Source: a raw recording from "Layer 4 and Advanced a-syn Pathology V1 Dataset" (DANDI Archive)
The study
Alpha-synuclein preformed fibrils, which seed Lewy-like aggregates, were injected into mouse primary visual cortex (V1), and neuronal calcium was imaged there in vivo 3-6 months later (layer 4) or at an advanced stage (11-13 months, other mice).

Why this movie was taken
It is one of many recordings, a spontaneous activity run 6 months after injection in a live Scnn1a-Cre:GCaMP8s mouse; no stimulus is stated. Whether this mouse got fibrils or was a control is not recorded. Two-photon imaging shows GCaMP8s, targeted mainly to layer 4 excitatory neurons; it brightens when they fire and does not label aggregates. Left: fluorescence, fixed contrast, gamma 0.8. Right: same field, dF/F above each pixel's 30th percentile in this clip, 0% (black) to +129% (white), extra smoothing, dim pixels damped; fine speckle is noise, embossed edges are tissue motion. Raw rate 10 Hz; 4 raw frames averaged per movie frame (0.4 s), so faster events are blurred. The clip is 150 frames, 0-59.6 s, from raw frames 59-658 of 3000. Frames were rigidly aligned (largest shift 4 px); bleaching was not corrected. Scale not recorded; the view may be rotated or mirrored. The excerpt was not chosen for content and may be uneventful.

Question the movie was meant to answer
Which cells or regions, if any, change in calcium signal during this minute, when, and are changes isolated or shared?

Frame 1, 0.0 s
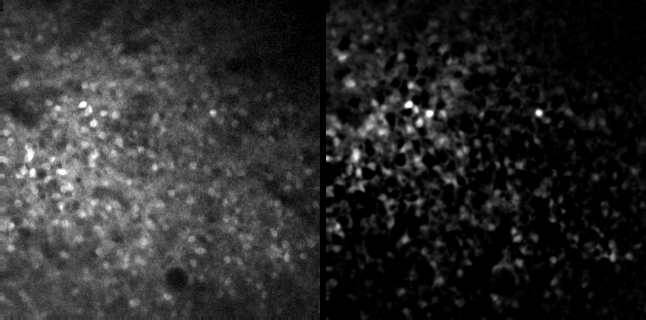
Layer 4 excitatory neurons, the main cortical recipients of visual thalamic input, fill this patch of V1 as densely packed small somata in a glowing mesh of dendrites and axons. They also excite one another, so they can fire without a stimulus, driven by thalamus, local recurrent input and behavioural state. Spikes open voltage-gated calcium channels, and GCaMP8s binds the incoming calcium and brightens; the signal outlasts the spikes, so each frame reports recent firing rather than single spikes. The round, unlabelled gap is probably a blood vessel cut across.

The recording asks whether spontaneous firing is isolated or shared. In other work, fibril seeding raised spontaneous activity and synchrony in layer 2/3 of somatosensory cortex nine months later (PMC8643497), but this mouse's treatment is unknown and GCaMP cannot show pathology.

At this moment activity looks sparse and uneven. A few somata in one loose cluster, plus one distant cell, are near the top of the dF/F range, while most neurons sit near or below baseline. Milder elevation spreads through the tissue around the cluster, suggesting shared local input or neuropil activity, although out-of-focus light could contribute. Because the baseline comes from the whole clip, a cell that is in focus now but not for most of the minute would look active without firing. One frame cannot show whether these neurons are starting or ending a response.

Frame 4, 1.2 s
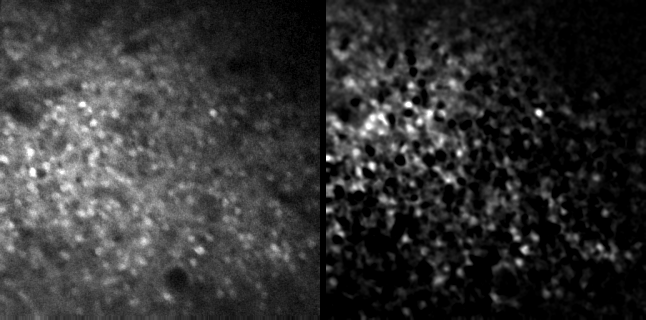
Activity seems to broaden from a few bright layer 4 neurons into the tissue around them, but displacement carries much of the change. The somata in the starting cluster stay bright through 0.4 s and then fade, so at 0.0 s they were near the peak or late in a response. Their slow decline fits calcium being pumped out and GCaMP8s unbinding after firing drops. The distant cell dips slightly at 0.8 s and is back at its starting level by 1.2 s.

By 1.2 s a compact patch beside the cluster has brightened, and the mesh between somata has risen across this half of the field, most steeply in the last 0.4 s. Synaptic drive shared among neighbours, from thalamus or recurrent layer 4 axons, would raise neuropil calcium this way, and it should lift somata or leave them alone. Instead, about a quarter of the somata gain more than 5% in that step while over a third lose as much, and dark edges flank some cells. A small depth shift, swapping soma for neuropil, would produce that mixture. Common input may still be present, but this rise is poor evidence for it.

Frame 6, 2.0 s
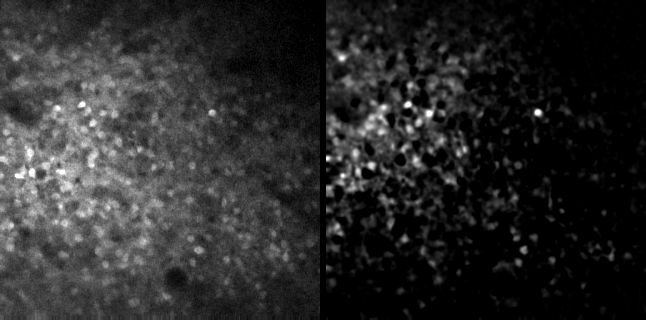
The shared rise is receding, leaving a more local group of active layer 4 neurons. Calcium signal falls first and furthest in the tissue away from the cluster, mostly by 1.6 s, while the patch beside it dims gradually and is still raised at 2.0 s. This fits a brief wave of common synaptic drive ending, with calcium cleared over a few hundred milliseconds and the patch still receiving input or simply starting from a higher level.

Somata also look crisper at 2.0 s, so part of the widespread rise and fall was probably a focal shift. The patch outlasts that change, which makes real activity there more likely.

Against this decline, two somata near the patch stay bright through 2.0 s, suggesting continued firing or slow decay. The distant cell dips at 1.6 s and brightens again at 2.0 s, and a soma near the field's edge also brightens; both could be new spikes, but refocusing could produce the same change.

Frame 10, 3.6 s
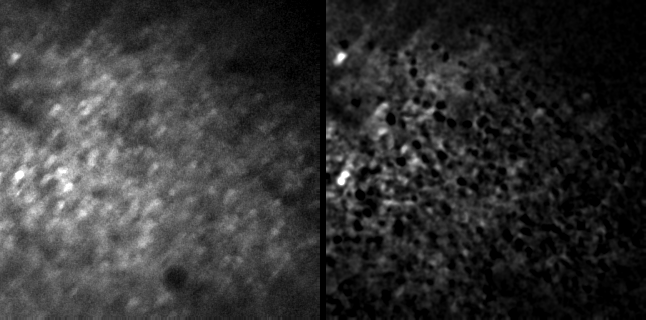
The layer 4 population holds a nearly steady pattern until 2.8 s, then the tissue moves and its activity can no longer be read cell by cell. The patch, the two somata near it and the distant cell barely change over those 0.8 s. Because GCaMP8s normally decays within a few hundred milliseconds, such a plateau needs sustained firing or another cause. Many bright somata sit beside dark, cell-sized gaps, suggesting the tissue is offset from its usual position, so my earlier reading of continued firing or slow decay now looks less secure. One cluster soma brightens at 2.8 s, possibly a brief burst, but its dimming by 3.2 s comes as the tissue starts to blur and need not mark the end of firing.

By 3.6 s every soma is smeared along the same oblique direction, so the mouse has probably moved. The distant cell's disappearance, the cluster's new bright pair and the wider haze may all be displacement. The soma near the field's edge brightened before the smear, making it the better candidate for real activity.

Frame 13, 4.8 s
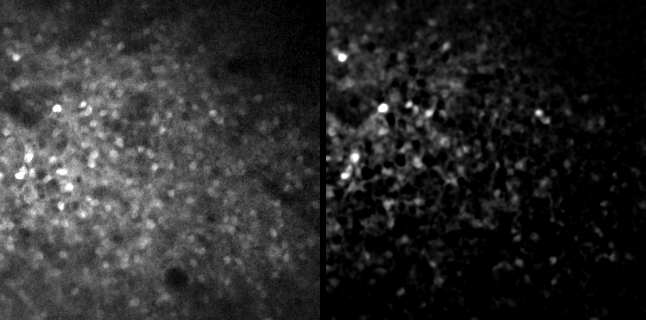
As the tissue steadies, activity resolves into a few individually active layer 4 neurons, while the shared signal recedes. The haze between somata falls from 4.0 s and is largely gone by 4.8 s in the half of the field away from the cluster. Because it fades as the somata sharpen, much of it was probably displacement, although a brief shared input could also be ending.

The best candidate for lasting new firing is a soma above the cluster, which brightens as the smear clears, reaches its high level by 4.4 s and stays there. A dark gap beside it barely changes, so displacement alone explains this rise poorly. In the half away from the cluster, two nearby somata flash together, peaking at 4.4 s at well over one and a half times their 3.6 s level and losing about half of that gain by 4.8 s. Their matching course suggests a short burst shared by the two. Within the cluster, one soma brightens as its neighbour dims slightly, so nearby cells there are not following one common drive. The soma near the field's edge stays bright throughout, as sustained firing would produce.

The cluster's bright signal outlasts the smear, so motion blur alone cannot explain it. Persistent dark gaps mean the tissue may still be offset, keeping smaller changes uncertain.

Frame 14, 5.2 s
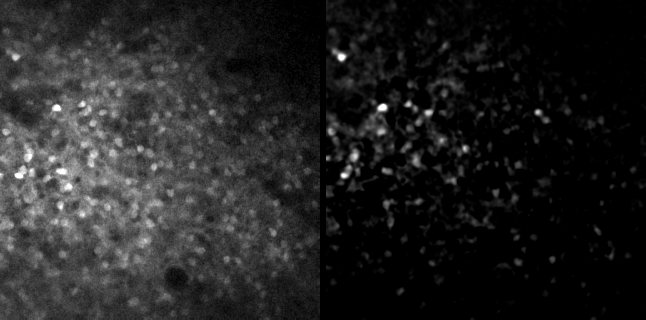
The shared signal drops further through the tissue, while a few layer 4 neurons keep their calcium high. The mesh between somata dims most around and above the cluster, within 0.4 s. That is quick enough for calcium clearance and GCaMP8s unbinding after a common input ends, but the dark cell-sized gaps also become less distinct, so the tissue returning toward its usual position could contribute.

The soma above the cluster and the one near the field's edge stay bright as their surroundings fall, so neuropil contamination cannot explain most of their signal; continued firing or slow clearance is likelier. Within the cluster, the upper soma dims clearly while the lower one stays high, strengthening the case that these neighbours are not following one common drive. A few other somata stand out more, but most of that is contrast against darker neuropil, and any small rises are too slight to call new firing.

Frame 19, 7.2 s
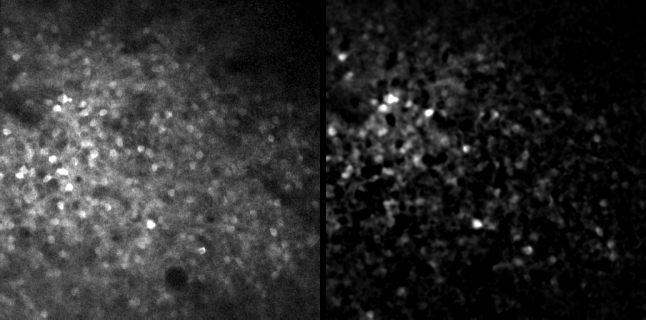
A quiet lull ends at 6.4 s with a rise shared by most of the layer 4 population, within which a few neurons fire strongly. Until 6.0 s the pattern is nearly steady. Then, within one frame, about three quarters of the somata gain more than 5% of their fluorescence and none loses that much. A depth shift should dim some cells while brightening others, so common synaptic input is the better reading.

The strongest responders are two somata, one between the cluster and the vessel and one beside the vessel, which brighten in that frame and stay bright. The second glows mainly around its rim, as expected when calcium rises in cytoplasm around a nucleus that excludes most GCaMP.

Next to the soma above the cluster, a tight group of cells takes its first step in the same frame and keeps building to 7.2 s. GCaMP8s rises much faster than this, so continued spiking or successive recruitment of neighbours is likelier than one spike. The mesh rises with them. Sharp dark gaps return too, but cells that do not respond would stand out dark in brighter neuropil, so the gaps alone do not show displacement.

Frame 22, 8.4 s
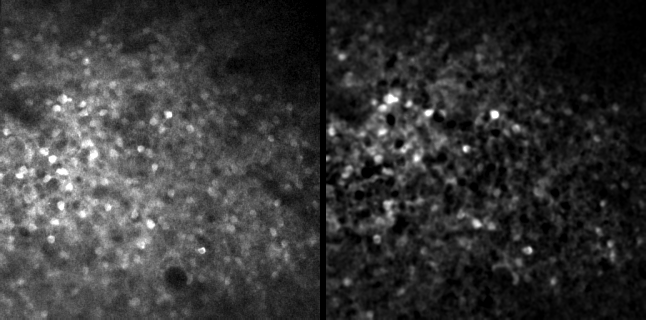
Several layer 4 neurons fire close together while a shared rise builds beneath them. The clearest recruit lies across the dark gaps from the tight group, on the side away from the field's edge. Its calcium climbs from 7.2 to 8.0 s and stays high, slower than GCaMP8s itself rises, so it probably fired repeatedly. The tight group and the vessel-side soma peak within the same second, and more somata peak between 7.6 and 8.4 s than independent timing would give.

Other neurons follow different courses. The soma between the cluster and the vessel fades steadily as its immediate neighbour rises at 7.6 s, the soma near the field's edge fades throughout, and a rim-bright soma emerges below the cluster at 8.4 s. Firing is therefore partly shared rather than either one synchronous volley or fully independent.

At 8.4 s the field as a whole brightens by about 7%. Most somata gain more than 5% over the previous frame and almost none falls as much, while the arrangement of cells does not change. A depth shift would raise some cells and lower others, so common synaptic input is likelier. The vessel brightens only about half as much as the tissue around it, so a change in illumination also explains the rise poorly.

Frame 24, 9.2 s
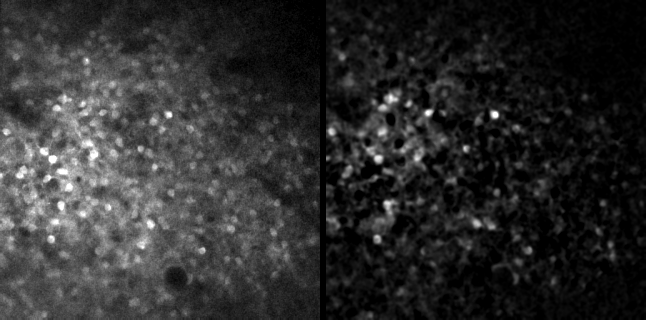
The weak shared rise is ending, while a few layer 4 neurons keep or raise their calcium. The mesh dims stepwise through 8.8 and 9.2 s, furthest in the half of the field away from the cluster; the tissue around the tight group stays raised, so common input may be lasting longer there. Dark gaps and the shaded vessel edge persist as the mesh falls, so a simple return of the tissue to its usual position explains the drop less well than calcium clearing after input wanes.

The recruit across the dark gaps stays near its peak, probably still spiking. The tight group and the vessel-side soma decline over the same 0.8 s, as expected when firing slows and calcium is cleared. Against this fall, the soma below the cluster brightens further and a cluster soma rises mainly by 9.2 s, making both good candidates for new firing. A soma at the field's edge also brightens modestly. These opposite courses again favour individual spiking over one synchronous volley.

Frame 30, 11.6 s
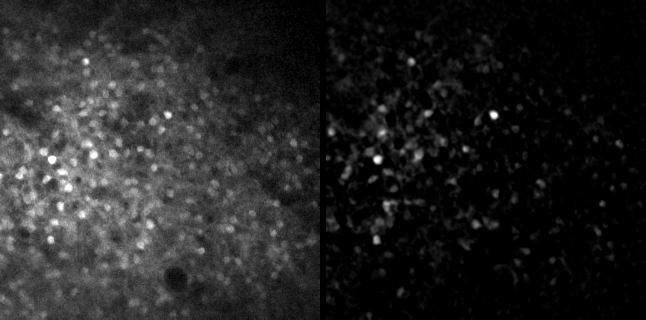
Two separated layer 4 neurons now dominate as the activity around them subsides. One, standing alone well away from the tight group, and one just beyond the dark gaps both strengthen by 10.4 s and stay bright through 11.6 s. GCaMP8s should decay well within that time, so repeated spiking is likely. They hold while their surroundings rise and fall, which argues against neuropil contamination. A soma at the upper margin of the active tissue brightens stepwise from 10.0 to 10.8 s, then dims slightly, consistent with a short burst; its peak falls in a displaced frame, but its rise starts earlier.

The tight group fades by 10.0 s, probably as firing slows. The nearer soma across the dark gaps instead drops within one frame at 10.8 s as the tissue shifts, so displacement is the likelier cause.

The mesh rises evenly at 10.4 s and falls by about half between 10.8 and 11.2 s. At 10.4 s the arrangement of cells has changed little, so common input may start the rise. At 10.8 s the arrangement shifts clearly, with as many somata losing more than 5% as gaining it, so displacement probably shapes the end of the event.

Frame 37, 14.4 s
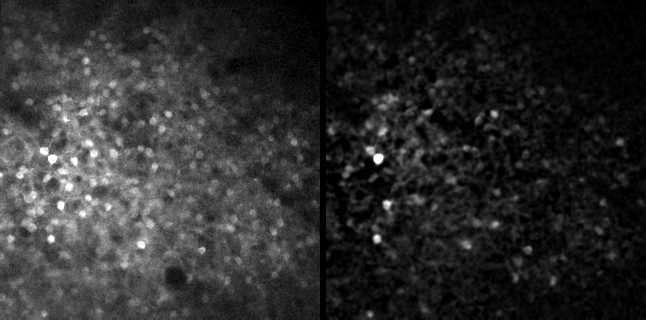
The two dominant layer 4 neurons now part ways, so they were probably not held up by one common drive. The soma standing alone fades gradually from 12.0 s to a modest level by 14.4 s, as expected when firing slows over seconds; GCaMP8s would clear faster if spiking had simply stopped. The soma just beyond the dark gaps instead strengthens from 12.8 s and tops the dF/F range, probably through continued or faster spiking.

Two smaller sources on the same side of the field dip until 12.4 s, then climb gradually, and the strong soma's immediate neighbour brightens mainly at 14.4 s. These could be loosely shared local recruitment. The soma at the upper margin is largely quiet by 12.8 s.

The mesh falls to 12.4 s, rises at 12.8 s, and spreads widely at 14.4 s. Shared synaptic input is the likelier cause of the last rise: about half the somata gain more than 5% in that frame, almost none loses as much, and the arrangement of cells stays the same. The dark cell-sized gaps that sharpen with it then mark cells that did not join in, and the strong soma's neighbour may be among those recruited.

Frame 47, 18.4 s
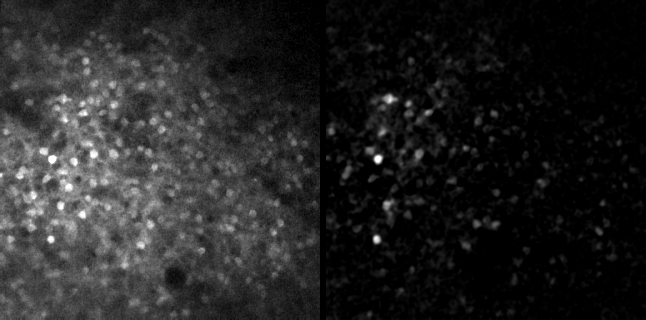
The shared signal ebbs, leaving a few layer 4 neurons on separate courses. The strong soma beyond the dark gaps stays near the top of the dF/F range throughout, probably by spiking repeatedly, since GCaMP8s would clear well within 4 s.

An unusual number of somata peak near 15 s, just after the field-wide rise, as common input would arrange. The vessel-side soma that fired at 6.4 s is one of them; it brightens again by 15.2 s and fades over about 3 s, as firing tapering off would produce. After that the cells diverge. The nearer of the two smaller sources fades, mainly by 15.6 s, while the farther dips at 15.2-15.6 s, then brightens by 16.4 s and holds.

On the strong soma's other side, the tight group fires a second time. Its calcium builds from 15.6 s to a peak at 18.0 s and begins to fall by 18.4 s. Over those seconds the mesh around it does not build in step, so local firing explains this better than neuropil does.

The mesh drops by 15.6 s, partly recovers by 17.6 s, and is lowest away from the active neurons at 18.4 s. Common input could wax and wane this way, but the strong soma's neighbour roughly follows the mesh, so neuropil contamination may explain its changes.

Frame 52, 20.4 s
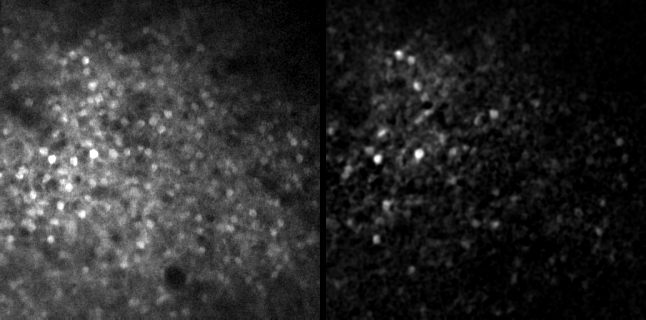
Activity is handed from one set of layer 4 neurons to another, while the strong soma beyond the dark gaps remains active throughout, probably by continued spiking. The tight group on its far side loses about half of its signal by 18.8 s and is faint by 20.0 s, as calcium clearing after its second bout of firing would produce. The farther of the two smaller sources dims mainly by 20.0 s, as slowing spikes would produce.

Meanwhile, a soma near the strong one climbs from 19.2 s and nears the top of the range by 20.4 s. Toward the upper margin one soma steps up at 19.2 s and holds, and two others climb in parallel from 18.8 s and peak in the same frame, at 20.4 s. Their matching course, shared with the soma near the strong one, suggests common local recruitment more than independent firing.

The mesh rises at 19.2 s and falls back by 19.6 s, while these somata keep or gain signal, so neuropil contamination explains them poorly. Another soma brightens at 18.8-19.6 s, then shrinks to a streak between dark gaps, making displacement a likely contributor there.

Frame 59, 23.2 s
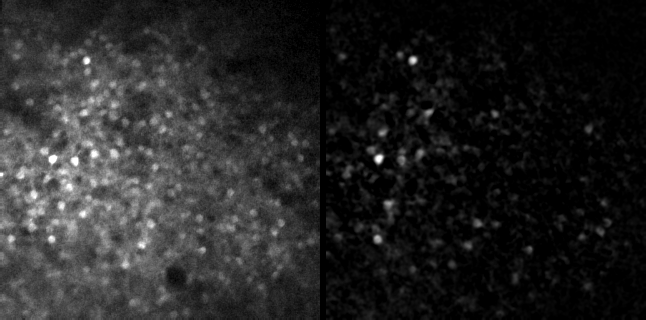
Layer 4 firing passes between close neighbours as the shared signal ebbs. At the upper margin, the soma that led at 20.4 s fades by 21.6 s, while the one beside it jumps to the top of the dF/F range at 21.2 s and stays near it through 22.8 s. Because both remain separately visible, displacement explains this exchange poorly. The later cell probably keeps spiking: from 21.2 s a thin process extending from it also glows faintly, as a proximal dendrite would if back-propagating spikes opened its calcium channels. A third soma just below this pair fades over the same period.

Of the two neighbouring bright somata, the one nearer the field's edge dips at 21.2-21.6 s and recovers to the top of the range, suggesting renewed firing. The other declines steadily, as slowing spikes would produce, though its distorted outline at 23.2 s means a focal shift may exaggerate the final drop. Between them, another soma brightens modestly by 22.8 s. These opposite courses favour individual spiking over one common drive.

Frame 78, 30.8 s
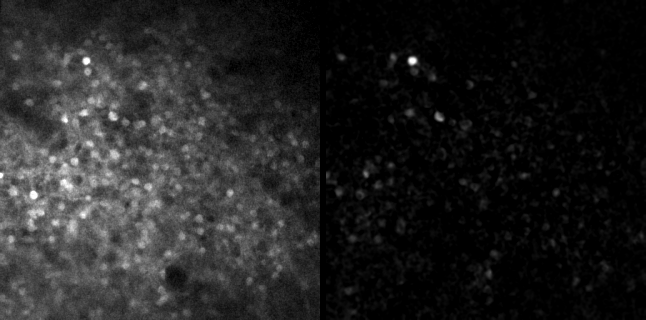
Firing persists in a few layer 4 neurons until the tissue jumps at 30.0 s. The upper-margin soma stays near the top of the dF/F range except for a partial dip around 27.2-28.0 s, probably through repeated spiking. The edge-side soma of the neighbouring pair weakens by 27.2 s and partly recovers at 28.4 s; another, farther from the upper margin, holds through 28.4 s. A lone soma in the half away from the cluster brightens by 27.2 s and dims by 28.4 s, as a short burst would. These separate courses argue against one common drive.

A shared event does occur at 26.0 s, when the field brightens by about 6% for under a second. Most somata gain and almost none loses, the arrangement of cells is steady and the vessel barely brightens, so this is good evidence of common synaptic input.

At 29.6 s the mesh rises again, but somata blur, and at 30.0 s some cells brighten while more dim. Arousal may contribute, although excitatory neurons in V1 layers 2/3 and 4 largely ignored locomotion in darkness in other work (PMC5030095); tissue motion is the simpler cause. By 30.8 s the haze is gone and the tissue has largely settled. The edge-side and farther somata lose signal during the jump and a soma below the upper margin appears in it, so none of these marks firing securely. The upper-margin soma stays bright across the jump, which makes its firing convincing.

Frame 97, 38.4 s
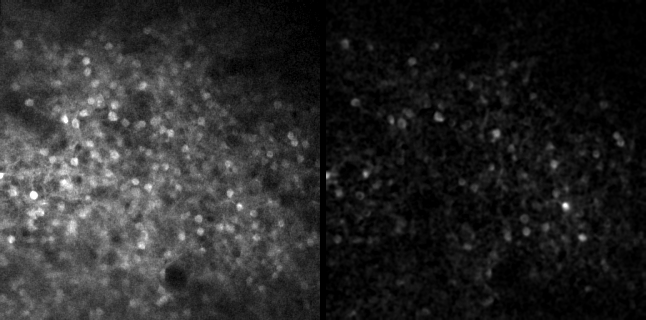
Firing winds down in the upper-margin soma while activity reappears elsewhere, first weakly and then in several cells at once. That soma stays near the top of the dF/F range through 32.0 s, then fades stepwise to a modest level by 38.4 s. GCaMP8s would clear faster after a single burst, so its spiking probably tapered off. Because it remains visible beside its steady neighbour as it dims, leaving focus explains the fade poorly.

The mesh rises for about one frame at 34.4 s and falls to a quiet low at 36.0 s. The vessel brightens nearly as much as the tissue around it at 34.4 s, so stray or changing light could account for that rise.

Between 37.2 and 38.4 s, a compact soma in the half away from the upper-margin cell brightens sharply, by about 70%. A second soma in the same half rises alongside it and peaks at 38.4 s, with smaller rises in scattered somata and the mesh. The arrangement of cells holds steady through the rise, so refocusing explains the two strong cells poorly; a shared input recruiting them, one harder than the other, is the likelier reading.

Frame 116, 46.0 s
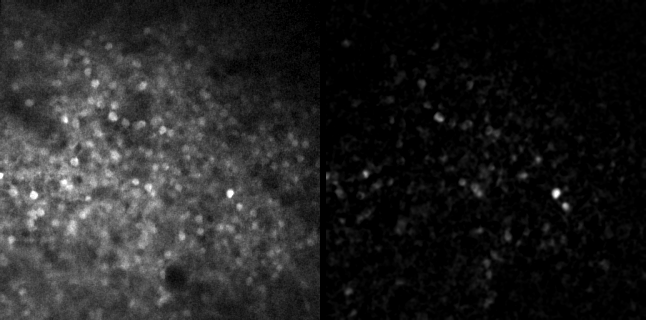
Firing passes between two neighbouring layer 4 neurons, against a population that is mostly quiet. The compact soma that led at 38.4 s dims by 40.8 s, returns to the top of the dF/F range at 43.6 s and falls again by 44.8 s, as two separate bursts would produce. Its neighbour stays modest until 44.8 s, then becomes the brightest cell by 46.0 s. Both somata remain distinct, with about a soma's width between them, so neither displacement nor neuropil contamination explains this exchange well. They may be recurrently connected or share input, but their different timing does not require either.

Nearer the middle of the field, two close somata and the tissue beside them brighten together by 44.8 s, which suggests a brief local input. One soma of the two fades by 46.0 s while the other stays raised, so their firing soon diverges. Another soma toward the upper margin holds a steady, moderate signal throughout, probably from ongoing spiking, though a lasting focal offset could mimic it.

The mesh and scattered somata lose their weak rise by 39.6 s, and a fainter one around 43.6 s also recedes, so shared activity stays slight.

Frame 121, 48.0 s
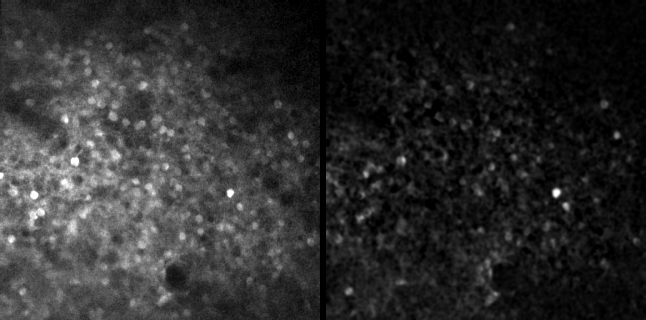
Layer 4 shifts from sparse firing to a weak, shared rise, while one neuron stays strongly active throughout. The brighter soma of the neighbouring pair remains near the top of the dF/F range for the full 2 s, probably through repeated spiking, since GCaMP8s would otherwise clear. Its neighbour dims by 46.8 s and then holds a lower signal.

The mesh is quiet until 46.8 s, then climbs steadily from 47.2 to 48.0 s across much of the field. Common synaptic input could build this way, since many more somata gain than lose, but the arrangement of cells also shifts slightly by 48.0 s, so displacement contributes.

The moderate upper-margin soma fades mainly by 48.0 s, just as the mesh rises, so a change of focus now seems a likely part of its signal. A soma in the dense, bright part of the field brightens at 47.6 s and further at 48.0 s, beyond its surroundings. It may be firing, but it rises as the other falls, and one small depth shift could do both. Two isolated somata at the sparser margin appear mainly at 48.0 s; spiking or refocusing could explain them.

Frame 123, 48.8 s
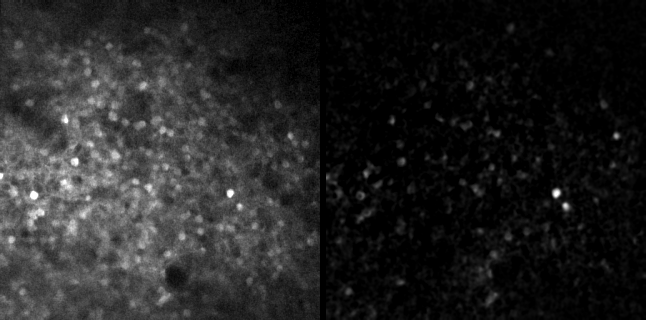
The weak shared rise ends within 0.8 s, leaving layer 4 firing concentrated in the neighbouring pair. The mesh falls in two steps, at 48.4 and 48.8 s, across most of the field. Calcium clearance after common input wanes would be fast enough, but the dark gaps and vessel-edge contrast soften too, so returning tissue probably contributes.

The brighter soma of the pair stays near the top of the dF/F range, while its dimmer neighbour brightens slightly again by 48.8 s. Because this gain comes as the mesh falls, neuropil contamination explains it poorly, and renewed spiking is likelier. Both cells are now active together, though their earlier alternation argues against a fixed common drive.

The soma in the dense part holds its signal through 48.4 s, when its surroundings have already dimmed, then drops sharply. A short burst would do this, but the tissue is displaced at 48.4 s and back by 48.8 s, so a change of focus is at least as likely. Of the two isolated margin somata, one peaks at 48.4 s and remains visible after the tissue returns, supporting brief firing; the other fades with the mesh, so refocusing remains plausible there.

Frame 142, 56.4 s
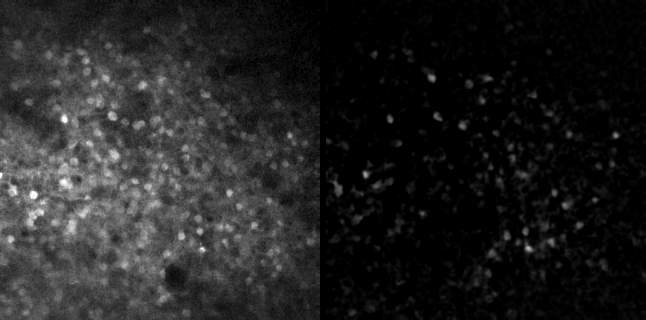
Layer 4 firing leaves the neighbouring pair and passes to separate neurons in turn, before a weak shared rise returns. The pair's brighter soma fades stepwise from 50.0 to 52.8 s and then holds a modest signal, as tapering spiking would produce; its neighbour has already dimmed by 50.0 s.

During the quiet, a soma in the dense part fires in two bouts, reaching the top of the dF/F range at 50.8-51.2 s, dipping to about half at 51.6 s and peaking again at 52.4 s, before weakening by 54.0 s. With the mesh nearly dark, this is good evidence of firing. Another soma near it flashes at 52.0 s and is gone within 2 s, and a sparse-margin soma peaks at 54.0 s and declines, both consistent with short bursts.

The mesh rises from 52.8 to 55.2 s, mostly in the half away from the cluster, as two somata above the vessel brighten. Common input could do this, and both dim by 56.4 s as the mesh recedes. From 55.2 s the vessel-side soma that fired at 6.4 and 15.2 s climbs again, to about 1.7 times its level at 54.8 s. It stays high as its neighbours fade, so its own spiking is likelier than displacement.

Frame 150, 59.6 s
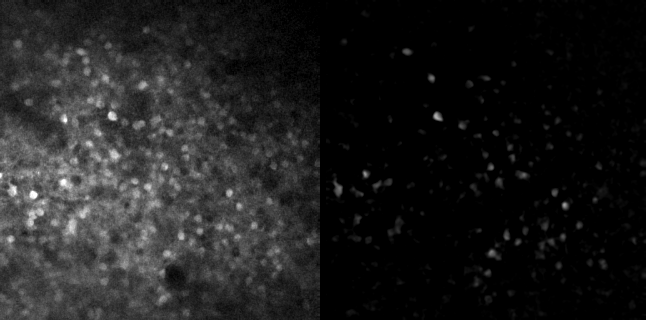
The clip ends as it began, with sparse firing in separate layer 4 neurons. The mesh rises across the field at 56.8 s, falls by 57.6 s, flickers up at 58.0 s and is nearly dark by 59.6 s. At 56.8 s just over half the somata gain more than 5%, almost none loses as much and the vessel does not brighten, so this weak, brief rise probably reflects common input.

Toward the upper margin, the soma that fired in two bouts at 50.8-52.4 s jumps again at 56.8 s, by about half, and stays bright to the end, probably by repeated spiking. A second peaks around 58.0-58.4 s and fades, as a short burst would. In the half away from the cluster, one member of the neighbouring pair brightens slightly at 58.0 s and the other leads by 59.6 s, as the mesh falls; this sequence favours individual firing over neuropil contamination.

The vessel-side soma fades gradually until 58.4 s and is largely dark by 59.6 s, a slow decline that suggests its spiking tapered off.

Over the minute, strong firing is mostly isolated or staggered, on top of brief rises that much of the population shares.

